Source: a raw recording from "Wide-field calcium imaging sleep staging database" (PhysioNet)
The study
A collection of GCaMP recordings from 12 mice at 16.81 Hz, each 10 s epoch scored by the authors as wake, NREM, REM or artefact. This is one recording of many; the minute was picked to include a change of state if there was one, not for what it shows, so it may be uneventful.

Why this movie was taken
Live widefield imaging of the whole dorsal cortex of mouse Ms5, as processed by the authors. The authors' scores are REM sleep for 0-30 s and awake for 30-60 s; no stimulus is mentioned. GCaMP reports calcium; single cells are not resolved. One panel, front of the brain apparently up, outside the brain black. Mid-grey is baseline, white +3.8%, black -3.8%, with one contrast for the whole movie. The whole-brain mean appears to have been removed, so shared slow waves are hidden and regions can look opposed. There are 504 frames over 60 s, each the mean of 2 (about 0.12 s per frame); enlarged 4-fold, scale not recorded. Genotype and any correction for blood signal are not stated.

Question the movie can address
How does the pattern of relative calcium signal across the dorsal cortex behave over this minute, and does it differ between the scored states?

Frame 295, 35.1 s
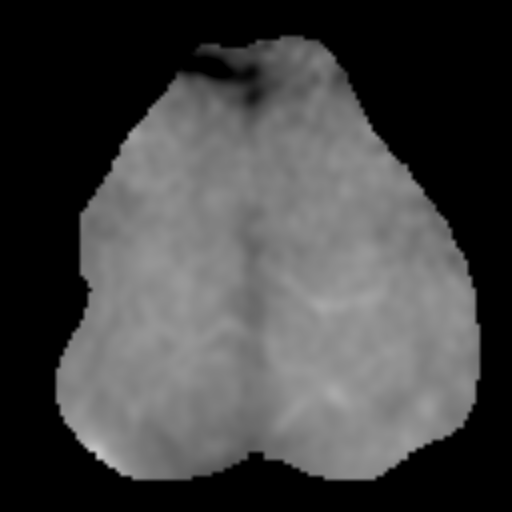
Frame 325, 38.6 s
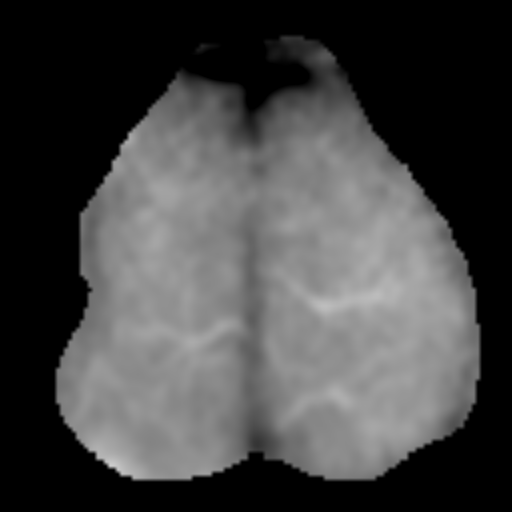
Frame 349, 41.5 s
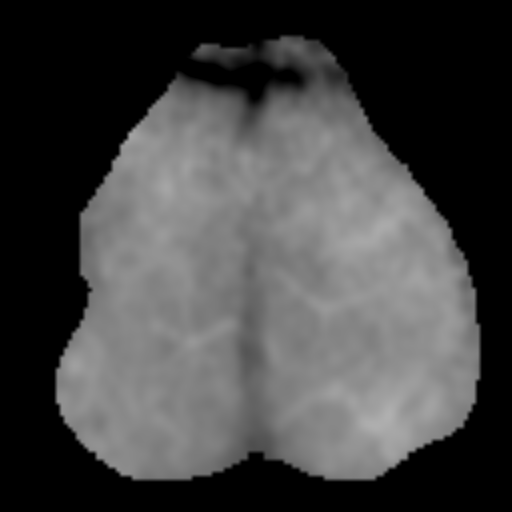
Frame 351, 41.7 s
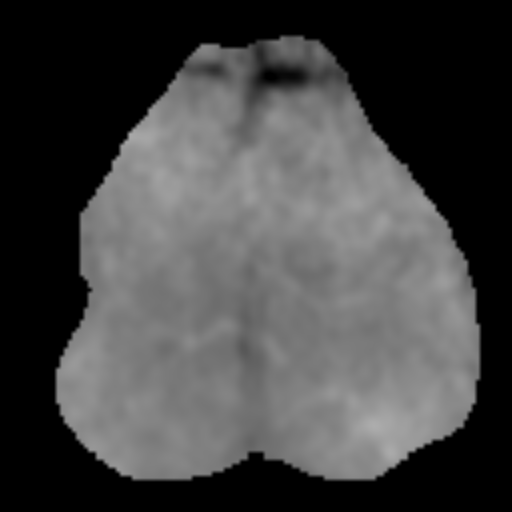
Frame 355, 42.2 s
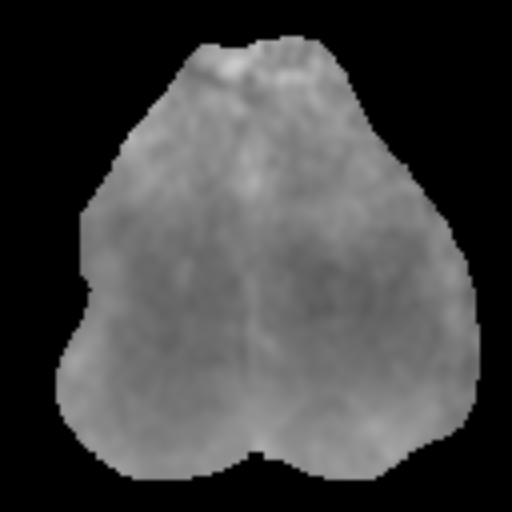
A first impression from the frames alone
A gap opens in the dark midline over medial frontal cortex and becomes the first bright midline spot of the reversal. Seen: the midline low is nearly continuous at 27.3 and 32.2-32.4 s, but from 34.1 s it is interrupted over medial frontal cortex (34.1, 38.6, 39.2, 41.0 s). At 41.5 s the gap is slightly raised, and at 42.2 s it is a raised elongated patch, broader than the thin midline strip seen later, before the posterior midline brightens clearly at 42.7 s. A single sinus changing blood content or moving would be expected to act along its length. Inference: medial secondary motor/cingulate cortex may raise its calcium during early waking, ahead of the whole-map flip. The notes treat the midline as one strip.

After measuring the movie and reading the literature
Frontal midline flips first; cause untested, blood likeliest
In the one waking from REM sleep that could be examined, the front of the dark line between the hemispheres turned bright about 0.1-0.25 s before the back, but its weak stretch was already there in REM, and a blood or processing effect is more likely than early frontal brain activity, although neither cause could be tested directly.

The line between the hemispheres, where the sagittal sinus should lie, is a poor place to read calcium: vessels change calibre within seconds of waking. The first reader saw this line break over medial frontal cortex from 34 s, then brighten there first, and proposed early M2/cingulate activity. No blood channel, movement record or unsubtracted map is available, so the cause is untested. The sequence was seen in 1 of 1 REM-to-wake reversal, in one mouse.

What is seen: at 38-41 s the frontal stretch lies 0.34% below its flanks, against 0.86-1.18% behind, and at 41.6-42 s it is the first midline segment above baseline. It precedes the posterior strip by 0.25 s by sigmoid fit and 0.12 s by cross-correlation. An earlier short-window lag gave the opposite sign.

What fails: the gap does not open on waking. Frontal depth relative to posterior depth is 0.23-0.44 in REM from 9 s and 0.17-0.43 at 30-42 s; this was the reader's own refutation test. The frontal midline's absolute signal stays near its REM prediction until about 41 s; the excess over flanks before then comes from darkening flanks. A few depth-matched frames do show a shallower gap in waking. The patch is no broader than the strip.

Whether it precedes the whole-map flip is undecided. Relative to flanks (41.60 s) it overlaps the parietal falls (41.69 and 41.73 s); by absolute signal it is earlier (41.41 s).

Blood is the likeliest cause, about 0.6. Vein-shaped lines brighten then darken, and a bright vein flips at 41.55 s. Gap and vein are anticorrelated in every period, but after removing parietal signal this vanishes in REM (-0.05) and remains modest in waking (-0.37, -0.34), so much of it is the shared map-wide signal. Subtracting the whole-brain mean can shift the sign and timing of every region together, but cannot alone make a narrow patch. Image shift of a pixel or more was not found up to 41.8 s; later it is untestable. Averaging of frame pairs limits timing to about 0.12 s.

Elsewhere in Ms5, in any state, the gap leads rows 80-98 in 3 of 4 upward and 2 of 7 downward steps. A bright frontal midline recurs in fc9, starting in NREM, and fc2, but fc4 has no gap; Ms7 and Ms8 do not tie the sign to waking.

Nearest known is the early haemoglobin fall in midline draining veins at locomotion onset (PMC11931294). What is left as new is a front-before-back order in one event.

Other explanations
(1) Genuine early rise of medial M2/cingulate calcium, about 0.17. FOR: absolute half-time 41.41 s, before parietal; excess over REM prediction from 41 s; first bright pixels at columns 61-62, beside the trough at about 64. AGAINST: gap already in REM; no independent rise at 32-41 s; width of the strip; vein flips at about the same time.
(2) Mean removal alone, about 0.15. FOR: partial correlations fall strongly once parietal signal is removed; flip occurs with the parietal fall. AGAINST: a constant subtracted from the whole frame cannot make a narrow patch above its flanks.
(3) Movement, about 0.08. FOR: trough centres drift left at rows 34-38 and 80-90 at 41.3-42.1 s. AGAINST: a vein-pattern match finds 0 px shift from 40 to 41.8 s (r 0.93 falling to 0.47) where a made 2-px shift is detected; after 42 s it fails (r about 0.2). That test cannot exclude sub-pixel or out-of-plane movement.

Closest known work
Nearest: PMC11931294 (opened in passages). Same: fast early haemoglobin fall in large midline draining veins and meningeal veins. Differs: locomotion onset, reflectance, not sleep or GCaMP.
PMC12119086 (opened in passages): calcium-independent GFP changes in ACC, authors suspect the sinus; awake running, no gradient along the sinus.
PMC7758068 (opened in passages): rapid arteriole constriction on waking from REM; no sinus result seen.
PMC9653484 (opened in passages): widefield calcium across sleep, global signal removed, motor cortex more active in wake and suppressed in REM; vessels masked, no midline sequence seen.
PMC10120783 (opened in passages): M2 connectivity around spontaneous locomotion starts; vessel pixels removed by hand; no sleep.
PMC4181491 (opening only): most dural vessels constrict during locomotion.
Left as new: only the front-before-back order along the midline, 1 event.

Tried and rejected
Repeated frames: none. Saturation: 0.27% low, 0.03% high; absolute gap means never near the limits. My first report said the lead was confined to this reversal; the step count withdraws that (3 of 4 upward, 2 of 7 downward). Whole-movie lag of the gap to rows 58-98 is zero, and some windows give the gap later by up to 0.24 s; lags are window-dependent. My suggestion of lateral movement is weakened by the registration test. Excess E residual at 32-41 s (2.4-4.4 REM SD) came from flanks. Depth-matched frames too few: 27 REM/4 wake and 1 REM/9 wake, though the wake values were higher, +0.06 against -0.21 and -0.04 against -0.34, which goes against the gap being unchanged relative to its flanks. REM ratios at 3-9 s negative because troughs vanish there; unused. No atlas registration: no landmarks or scale.

